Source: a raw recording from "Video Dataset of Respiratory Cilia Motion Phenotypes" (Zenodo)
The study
The authors filmed pieces of mouse trachea under different temperatures, drugs and ACE2 manipulations, to build a benchmark set of 872 videos for developing computer methods that measure how airway cilia move. Tracheas of BALB/c mice aged 6-10 weeks were cut into ring segments, kept in L-15 medium at 4 C and imaged within 2 days.

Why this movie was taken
It is one of 14 control fields, with no stimulus recorded during the clip. At least three independent ciliated edges per sample were filmed. The name suggests preparation 1, 22 C, field 5 (inferred); the number of mice is unknown. Live, unlabelled tissue is seen by DIC in one focal plane, with the ciliated edge from the side; grey is transmitted light, not a marker. The view is 64 µm wide (0.0998 µm per pixel). There are 125 frames, 8 ms apart, covering 0 to 0.992 s, timed from the stated 250 frames/s. Each frame averages two raw frames, so very fast motion is blurred; there is no registration. Small motionless dark specks are probably dust in the optics, and faint lines camera pattern (both inferred). The direction of the larynx is unknown.

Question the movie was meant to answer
What motion, if any, is there along the ciliated edge of untreated trachea at 22 C, where is it, and how regular and how fast is it?

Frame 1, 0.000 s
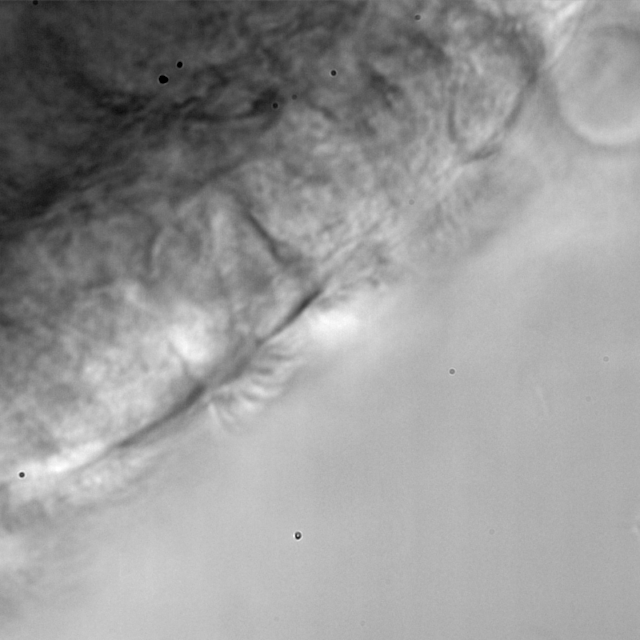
This is the airway lining of mouse trachea in profile: a sheet of epithelial cells on darker underlying tissue, facing the fluid that fills the lumen side. In such epithelium, multiciliated cells sit among secretory cells, with basal cells beneath. Each multiciliated cell carries a few hundred motile cilia anchored by basal bodies at its apex. Axonemal dyneins, burning ATP, slide the microtubule doublets to bend each cilium through a fast effective stroke and a recovery stroke; slight phase lags between neighbours make metachronal waves that move mucus toward the larynx. This untreated control asks how much of that beating persists at 22 °C, cooler than the body, and how fast and regular it is.

Here the epithelium looks largely intact, with a continuous apical border. One tuft is in focus, roughly 10 µm along the border, probably one or two cells, with cilia about 5 µm long resolved as separate curved strands or bundles. They splay at different angles, which could reflect different beat phases or simply resting splay; one frame cannot show beating. The smooth border on either side may belong to non-ciliated cells or have cilia outside the focal plane, and a hazy fringe farther along may be defocused cilia. The round body beyond the tissue is possibly a shed cell.

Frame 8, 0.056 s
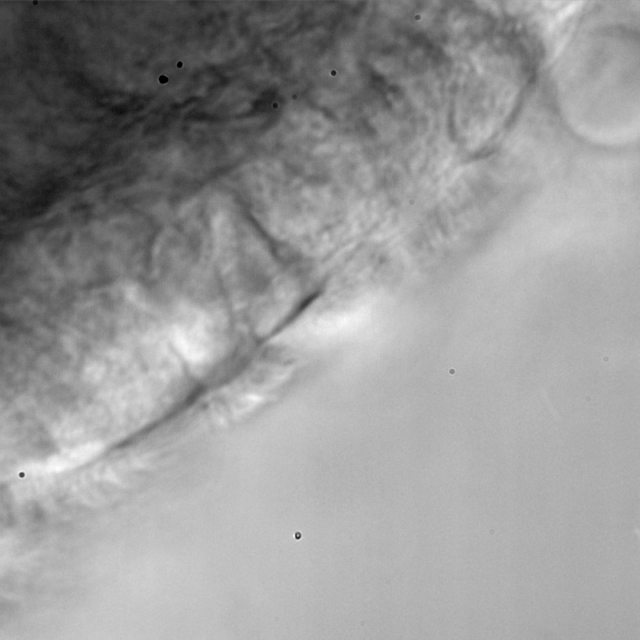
The cilia are beating: the resolved tuft changes shape while the cell bodies and apical border beneath it stay put, so the bending comes from the cilia themselves, presumably through dynein-driven sliding, rather than from tissue drift. Over 56 ms the separate, splayed strands gradually regroup into a lower, more crowded fringe, with many distal parts lying more obliquely along the border. No abrupt sweep appears and the tuft does not regain its starting pose, so this is probably only part of a cycle, longer than about 56 ms. The slow change would fit a recovery phase, but stroke direction cannot yet be assigned.

Motion is not confined to this tuft. The hazy fringe farther along the border now shows shifting fine strands, supporting the earlier guess of defocused cilia, and the fringe near the round body also changes texture. The bright patch beside the tuft lengthens too, so that neighbouring stretch probably carries out-of-focus cilia rather than being bare. Regularity needs repeated cycles.

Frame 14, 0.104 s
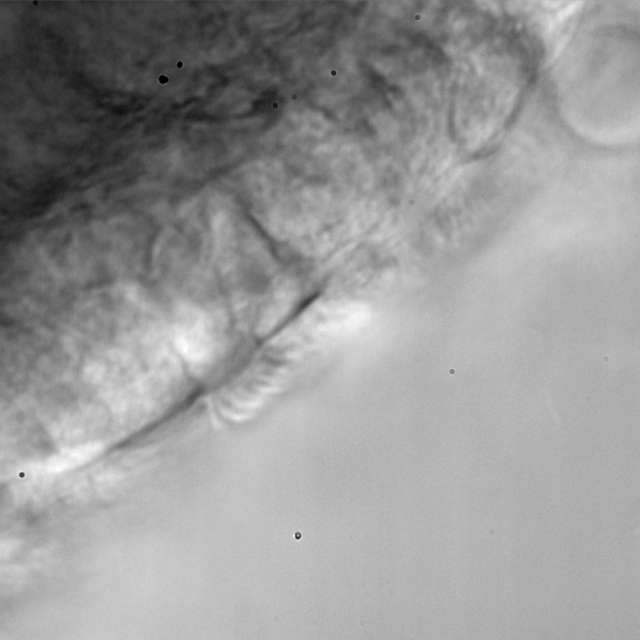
The tuft's cilia pass through a strongly bent phase together. Over these 48 ms the crowded, oblique fringe opens gradually into about half a dozen evenly spaced, nearly parallel strands, each leaving the border and then curving its tip along it toward the bright neighbouring patch. With spacings above a micron, these are probably small groups of cilia. Similar curvature in adjacent groups means they bend nearly in phase, as expected when basal bodies share an orientation and fluid couples neighbours. At the opposite end of the tuft, one strand now stands straighter, hinting at a small phase lag.

Such curvature fits a recovery phase, but no fast sweep has appeared, so stroke direction remains open. The strands are separate again, as at the start, yet the tuft as a whole has not regained its opening pose: bends and gaps lie in different places. A full cycle therefore probably takes longer than 104 ms, which means a beat slower than about 10 Hz. The adjoining patch and the fringe farther along also keep changing, so several ciliated stretches are active while the cells stay still.

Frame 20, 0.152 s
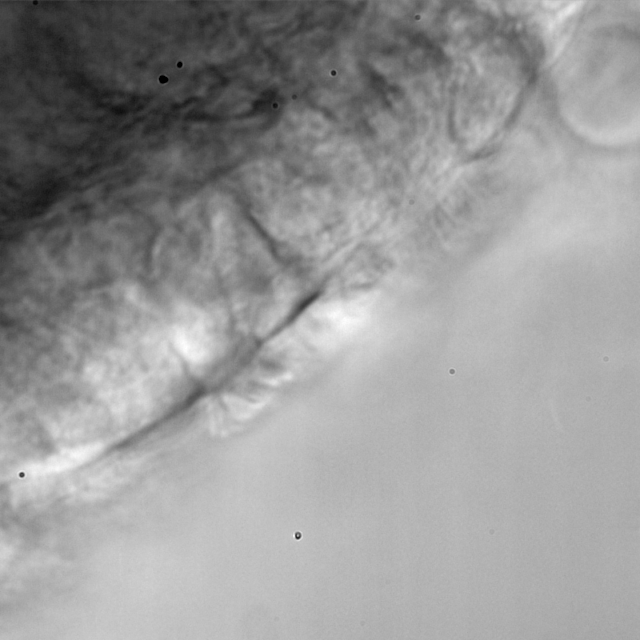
The in-focus cilia are losing the close alignment they had 48 ms ago, as groups within the tuft unbend to different degrees. At the end away from the bright patch, the strands straighten step by step and reach farther into the lumen, while those nearer the patch stay oblique and merge into uneven, partly overlapping bundles. This strengthens the earlier hint of a phase lag across the tuft. A travelling metachronal wave could produce it, but so could cilia at different depths or loosely coupled neighbours, and I cannot follow a crest moving along the border.

About 5 µm above the border, bent tips travel smoothly away from the patch, some 4 µm between about 0.085 and 0.135 s, or roughly 80 µm/s. Tips trailing toward the patch while the cilia move the other way would suit a recovery stroke, though its fast counterpart has not been seen. The tuft repeats no earlier pose, so by now a single cycle probably exceeds 150 ms. The defocused fringe on the far side of the smooth border also keeps shifting while the cell bodies hold still, so activity there is probably ciliary too.

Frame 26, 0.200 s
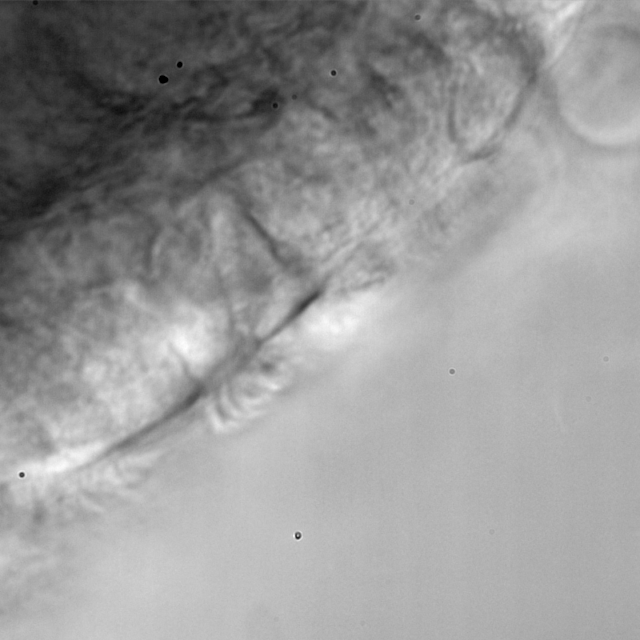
The tuft's cilia take up a shared hooked posture again, but at a different point in the beat from the hooks at 0.104 s. The splayed, overlapping bundles separate gradually into closely spaced, nearly parallel strands whose distal parts curve along the border toward the bright patch. The strands that had straightened at the opposite end are hooked by mid-interval, and the even comb emerges over the last 24 ms or so. The outline recalls the earlier comb, yet the groups stand taller, farther from the patch and with different spacing, so the tuft as a whole has not repeated itself. Comb-like alignment can evidently occur at more than one phase and is a poor clock; after 200 ms no full cycle is yet clear.

The regained alignment suggests the earlier splay was a transient phase spread rather than lost coordination, probably because shared orientation and fluid coupling keep neighbours together. The fringe beyond the smooth border also resolves into oblique strands, supporting active cilia there, though its phase relation to the tuft is unclear. No fast sweep is distinguishable, so the hooked posture still cannot be firmly assigned to a stroke.

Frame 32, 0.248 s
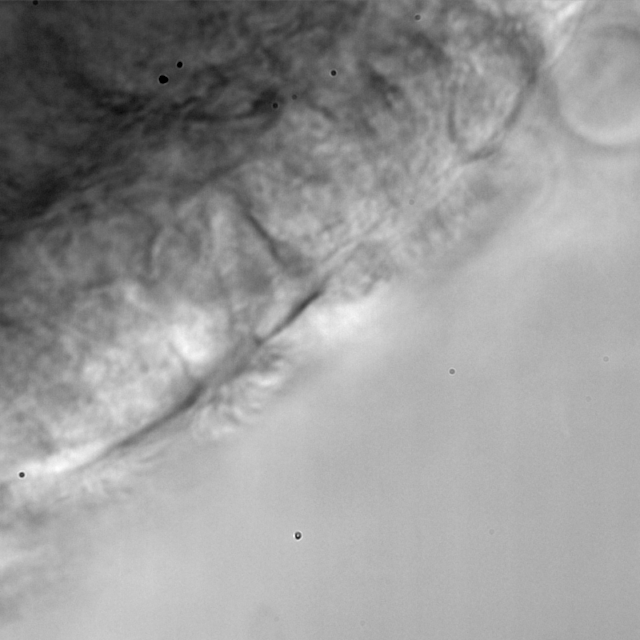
The far end of the tuft reaches its greatest excursion away from the bright patch, as the shared hooked posture breaks up. The comb persists for about 16 ms; then, from about 0.224 s, strands at that end swing out roughly a micron beyond their earlier limit, cross and blur. Strands nearer the patch stay roughly parallel longer, and by now the tuft is a set of uneven, overlapping bundles. This end changes quickly through 0.20-0.25 s, which suggests that the slow bend is giving way to another part of the beat. The order from end to end suggests a phase difference across the tuft, perhaps metachronal, but overlap of cilia at different depths could also produce it.

The tuft now begins to resemble its opening poses at 0.000-0.024 s, the first hint of a return, which would make the cycle some 220-250 ms long. Toward the round body, fine striations appear in the previously smooth fringe, while strands in the fringe at the opposite end become less distinct. Both stretches are probably beating, with unknown relative phase. The cell bodies stay still, and no stroke direction can yet be assigned.

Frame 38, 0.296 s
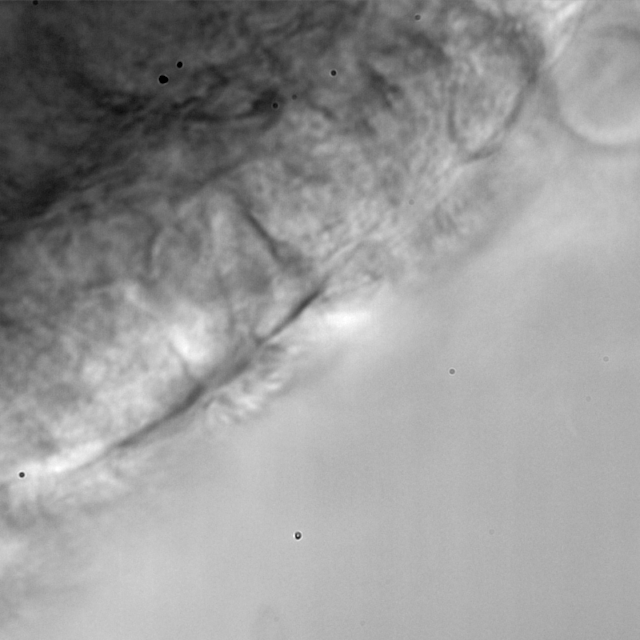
The tuft's cilia complete their first recognisable cycle: by 0.296 s the pattern of bundles closely resembles the one at about 0.040 s, some 256 ms earlier, so the beat is near 4 Hz. The groups at the end away from the bright patch curl into broad hooks by 0.264 s, open into splayed, straighter strands by about 0.272 s, and from 0.280 s realign with their distal parts leaning toward the patch.

That end changes fastest around 0.248-0.264 s, spread over several frames rather than in one jump. Just then a faint trace more than 6 µm above the border swings about 5 µm toward the patch in some 35 ms, roughly 140 µm/s, higher and faster than the bent tips that moved the other way. In isolated mouse tracheal cilia the effective stroke is faster and takes the higher path (PMC6197291), so the effective stroke here probably points toward the patch, although one faint trace is thin evidence. The defocused fringe shifts from oblique to more upright strands, and the bright patch tightens, probably because cilia there are beating too, while the cell bodies stay still.

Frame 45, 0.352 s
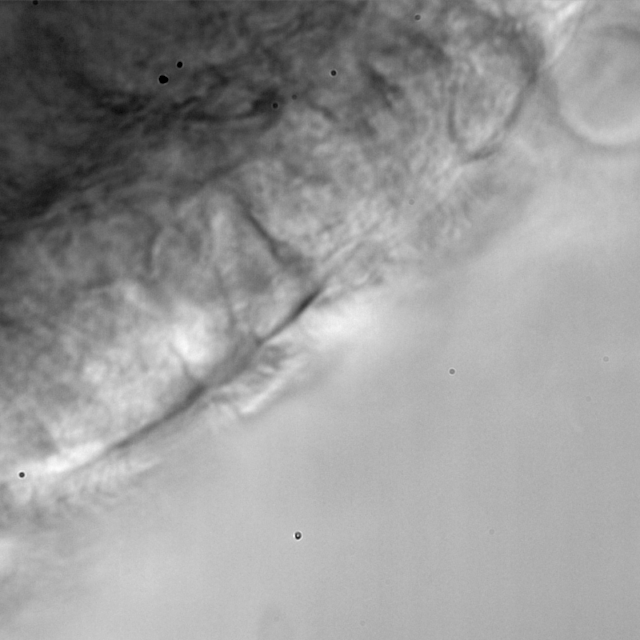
The tuft's cilia lean over toward the bright patch and lie down along the border. The groups at the end away from the patch curl into hooks by 0.312-0.320 s, then their distal parts fold over their neighbours. By 0.352 s several have merged into one long, smooth bundle lying almost parallel to the border, while fainter strands at that same end point more nearly outward. Movement during this lowering is on balance toward the patch, so it may be the end of an effective stroke; a recovery bend seen partly out of plane is not excluded.

The pose recalls the crowded, oblique fringe at about 0.072 s, 280 ms earlier, which supports a cycle near 4 Hz, although the bundle is tighter this time, so successive cycles vary in shape. The fringe beyond the smooth border sharpens into short, parallel oblique strands from about 0.336 s, while the tuft itself is folding down, so the two stretches probably do not beat in a fixed phase. The cell bodies stay still.

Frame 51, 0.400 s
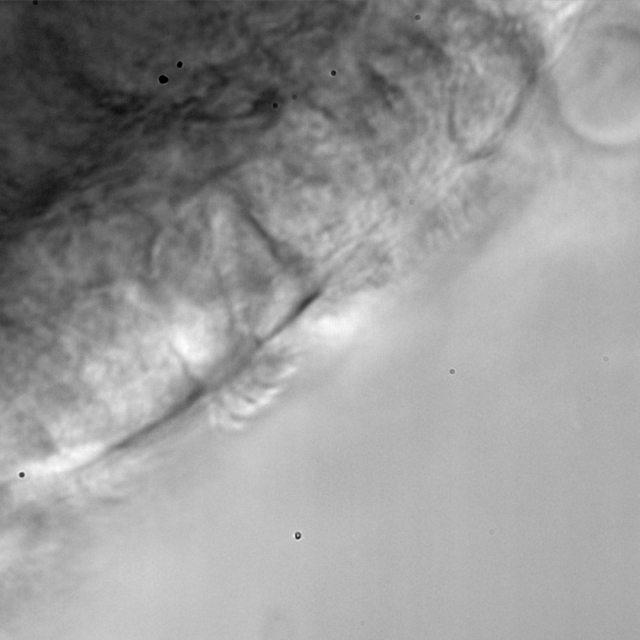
The tuft's cilia unfold from their low phase into evenly spaced hooks, a step they also passed through about 264 ms earlier. The merged bundle lying along the border breaks up from about 0.360 s. The groups at the end away from the bright patch curl into hooks by 0.376 s, and from 0.384 s a comb of nearly parallel strands is clear, most even at 0.392-0.400 s. As it forms, bent tips about 5 µm above the border again move smoothly away from the patch at roughly 60 µm/s, as they did near 0.09-0.14 s. Their tips trail toward the patch, so this is probably the recovery stroke.

The whole tuft now matches its pose at about 0.136 s rather than the comb near 0.296 s, so a cycle near 4 Hz gains support and the comb outline alone is not a reliable marker of phase. The fringe beyond the smooth border loses its short oblique strands as the tuft's comb forms, while striations reappear toward the round body. These stretches are probably beating too, out of step with the tuft, above cells that stay still.

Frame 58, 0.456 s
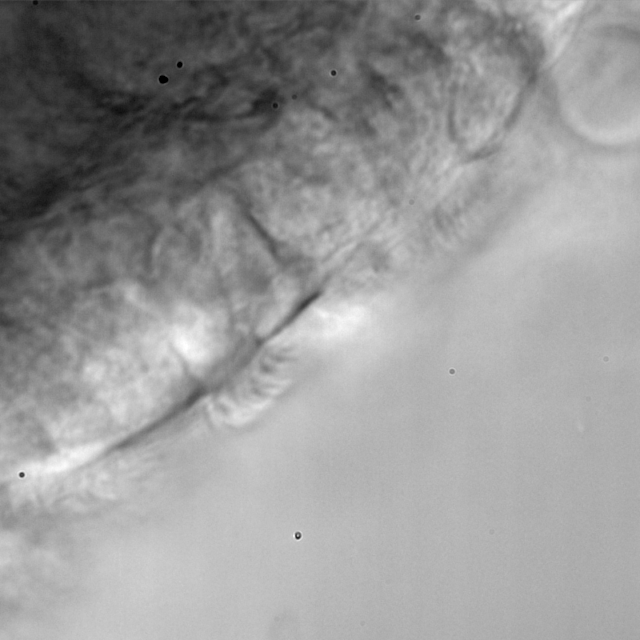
The tuft's cilia continue the same probable recovery phase: their hooks rearrange without completing another beat. At the end away from the bright patch, strands straighten and separate by 0.408-0.416 s while their neighbours merge into oblique bundles. By 0.440 s the groups are parallel again, and by 0.456 s their distal parts curl along the border into a nearly continuous outer edge. The comb-like look returns within 40-56 ms, but the whole tuft most resembles its state at about 0.168 s, 288 ms earlier, so this is one step within a slow cycle of roughly 3.5-4 Hz and not a sign of a faster beat.

Slow, stepwise change with tips trailing toward the patch suits a recovery stroke, though cilia at several depths contribute to the bundles. Faint defocused bodies in the lumen drift by about half a micron over this interval, partly along the epithelium toward the patch side but mostly away from it, so they need not be carried by this tuft. The fringe beyond the smooth border keeps changing texture, consistent with beating there, while the cell bodies stay still.

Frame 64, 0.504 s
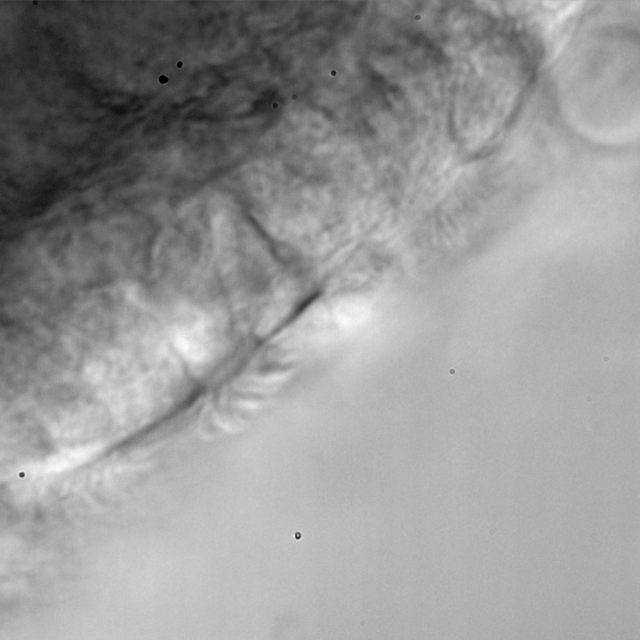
The tuft swings back out to the side away from the bright patch, repeating the excursion it made at about 0.22-0.25 s. Its distal parts form a smooth, oblique outer bundle by 0.464 s, which splits from 0.472 s. By 0.480 s about six hooked groups stand evenly spaced, and by 0.504 s those at the far end have moved out to their limit while the patch-side groups are straighter and extend toward the patch. The far end changes quickly through this interval, as it did near 0.20-0.26 s.

The tuft now most resembles its state at 0.216 s, 288 ms earlier, so a second cycle is nearly closed and the beat stays near 3.5-4 Hz. The oblique bundle at 0.464 s is not a repeat of the flattened pose at 0.352 s, because the hooked groups beneath it lie in different places. The far excursion probably ends the recovery stroke, although no clean effective sweep is visible here. Fine strands sharpen in the fringes on both sides, probably from beating there too, while the cell bodies stay still.

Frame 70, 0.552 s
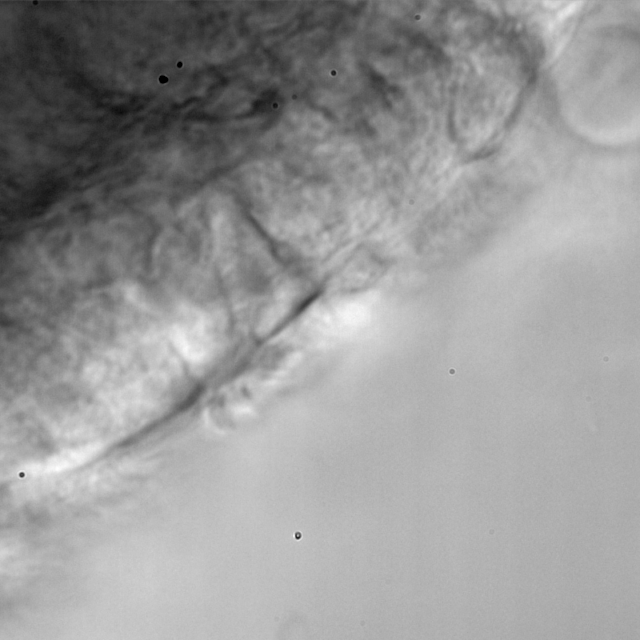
The tuft's far end turns around at its outer limit and begins to move back toward the bright patch, as it did about 280 ms earlier. From about 0.512 s the groups at that end cross and lose their even spacing, and their fastest change falls at 0.504-0.528 s. By 0.536-0.544 s they stand as short, upright hooks, while groups nearer the patch lie down into a smooth bundle along the border. The whole tuft now resembles its state at about 0.272 s, so the turn-around recurs roughly once per 280 ms, a beat near 3.6 Hz. The two ends differ in posture, which a phase lag or cilia at different depths could explain.

Faint bodies in the lumen drift on by roughly 0.4 µm, slightly toward the patch side but mostly away from the epithelium. That path could be slow chamber flow as well as transport by these cilia, so it is weak evidence for stroke direction. The fringe beyond the smooth border briefly resolves oblique strands near 0.536 s, and the striations toward the round body fade, consistent with continued beating there.

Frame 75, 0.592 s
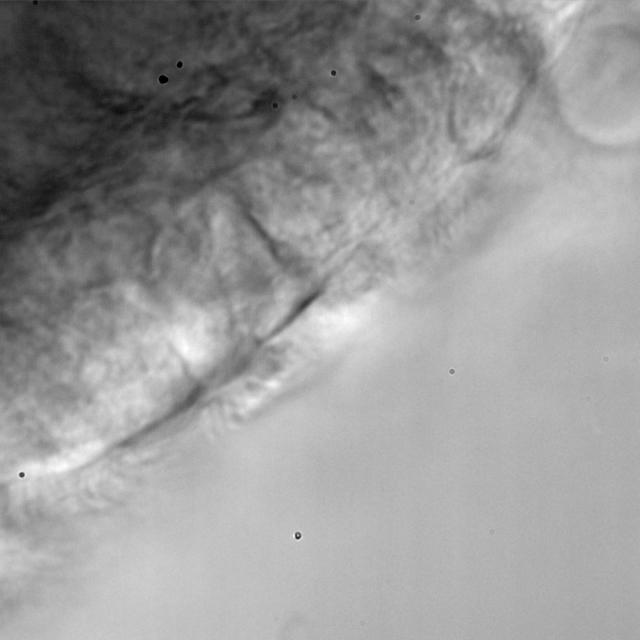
The tuft's cilia lean toward the bright patch and settle under a smooth outer edge, much as they did about 250 ms earlier. The short, upright hooks at the end away from the patch persist to 0.560 s, uncurl by 0.568-0.576 s and stand as narrow, nearly parallel strands by 0.584-0.592 s. Groups nearer the patch stay partly merged, with distal parts lying along the border. The whole tuft matches its state at about 0.344 s, just before the long bundle of 0.352 s, so hooks uncurling and cilia lowering belong to one repeating sequence of roughly 250-280 ms.

Net movement of the tuft between about 0.55 and 0.61 s is again toward the patch, which fits the same probable effective phase as at 0.30-0.35 s, although no clean sweep is resolved. The strands at the far end could be lagging or lie at another depth. Fine strands sharpen in the fringes on both sides by 0.592 s, consistent with continued beating there, and the cell bodies stay still.

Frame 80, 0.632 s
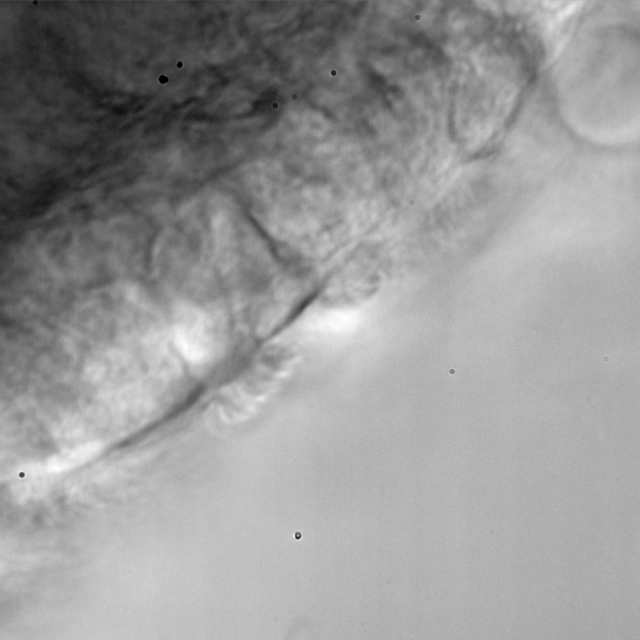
The tuft's cilia come out of their low phase and hook again across most of its length. At 0.592 s the patch-side distal parts were still lying in a smooth bundle along the border. That bundle shortens and breaks up by 0.608-0.616 s, and by 0.624 s roughly six or seven hooked, nearly parallel groups span the tuft. The pose resembles the unfolding at about 0.344-0.376 s, so this is the same step one cycle later, after roughly 255-290 ms, and the beat remains near 3.5-4 Hz.

The two ends are clearly not in the same phase, but the direction of the lag is uncertain. Strands separate at the far end first and at the patch side some 15-30 ms later, whereas the outer reach of the tuft falls on the patch side by about 0.600 s and toward the far end some 50 ms after that. A metachronal wave, a sideways sweep of the tips or layers at different depths could each produce this. Dark, curved strands also sharpen beside the patch as the fringe beyond the smooth border loses its fine strands, consistent with beating in both. The faint lumen bodies keep drifting, mostly away from the epithelium.

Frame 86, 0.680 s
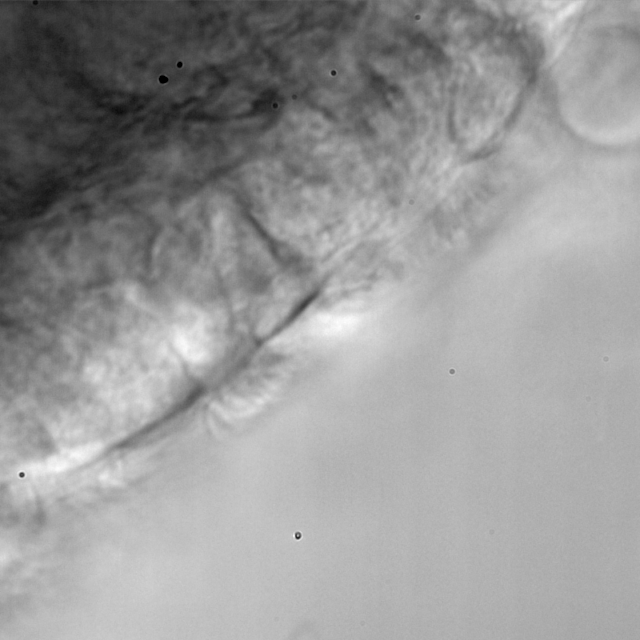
The tuft's cilia continue their probable recovery phase through hooks and aligned strands. The comb holds until about 0.640 s; then groups at the end away from the bright patch gather into a few broad hooks by 0.656-0.664 s. These open into fine, nearly parallel strands at 0.672 s, and by 0.680 s most distal parts lean toward the patch under a smooth outer edge, while a few strands at the far end point outward.

The whole tuft now matches its state at about 0.408-0.440 s, 240-270 ms earlier, when it was also between a comb and its far excursion. Hooks and comb-like alignment therefore come and go within one slow cycle near 4 Hz, and counting them would overstate the beat. This cycle looks less orderly than the last, with the tips' movement away from the patch interrupted by a brief reversal, so shape varies more than timing. The strands beside the patch change from strongly curved to flatter, and a dark, more upright strand appears in the fringe beyond the smooth border, so those cilia are probably beating too, over cells that stay still.

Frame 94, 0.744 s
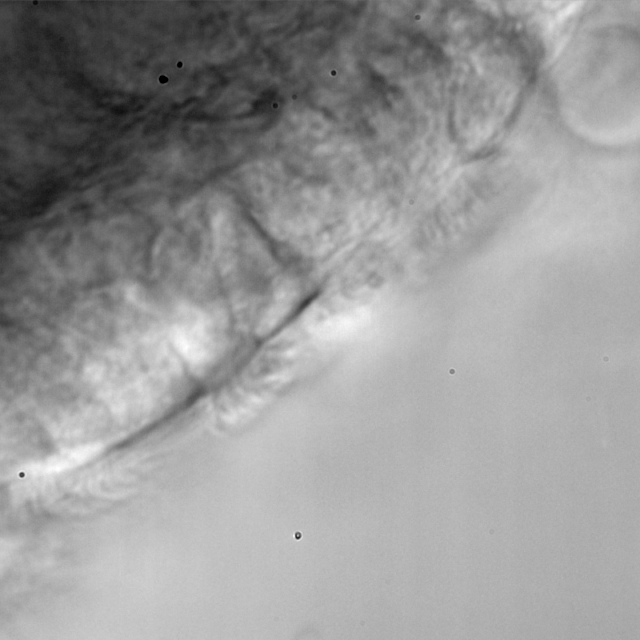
The cilia beyond the smooth border now show their own comb, the clearest evidence that this stretch beats like the tuft. Its hazy fringe begins resolving by about 0.720 s, and by 0.744 s holds a row of fine, nearly parallel strands curving toward the bright patch, as the tuft's do. Similar strands stood there at 0.592 s, about 150 ms earlier, so this stretch probably beats near 7 Hz, faster than the tuft. The shared curvature suggests a common beat orientation, presumably set by aligned basal bodies, but with such different rates the match in posture at 0.744 s is probably a passing coincidence of phases. Striations also sharpen toward the round body.

Within the tuft, the hooked groups give way to short oblique strands by 0.704 s, blur into a compact bundle at 0.712 s, hook again at 0.720 s and then separate into aligned strands by 0.736-0.744 s. The whole tuft most resembles its state at about 0.456 s, 288 ms earlier, though less closely than in the previous cycles, so its rhythm near 3.5-4 Hz persists with changing shape. The lumen bodies drift on by roughly half a micron, mostly away from the epithelium.

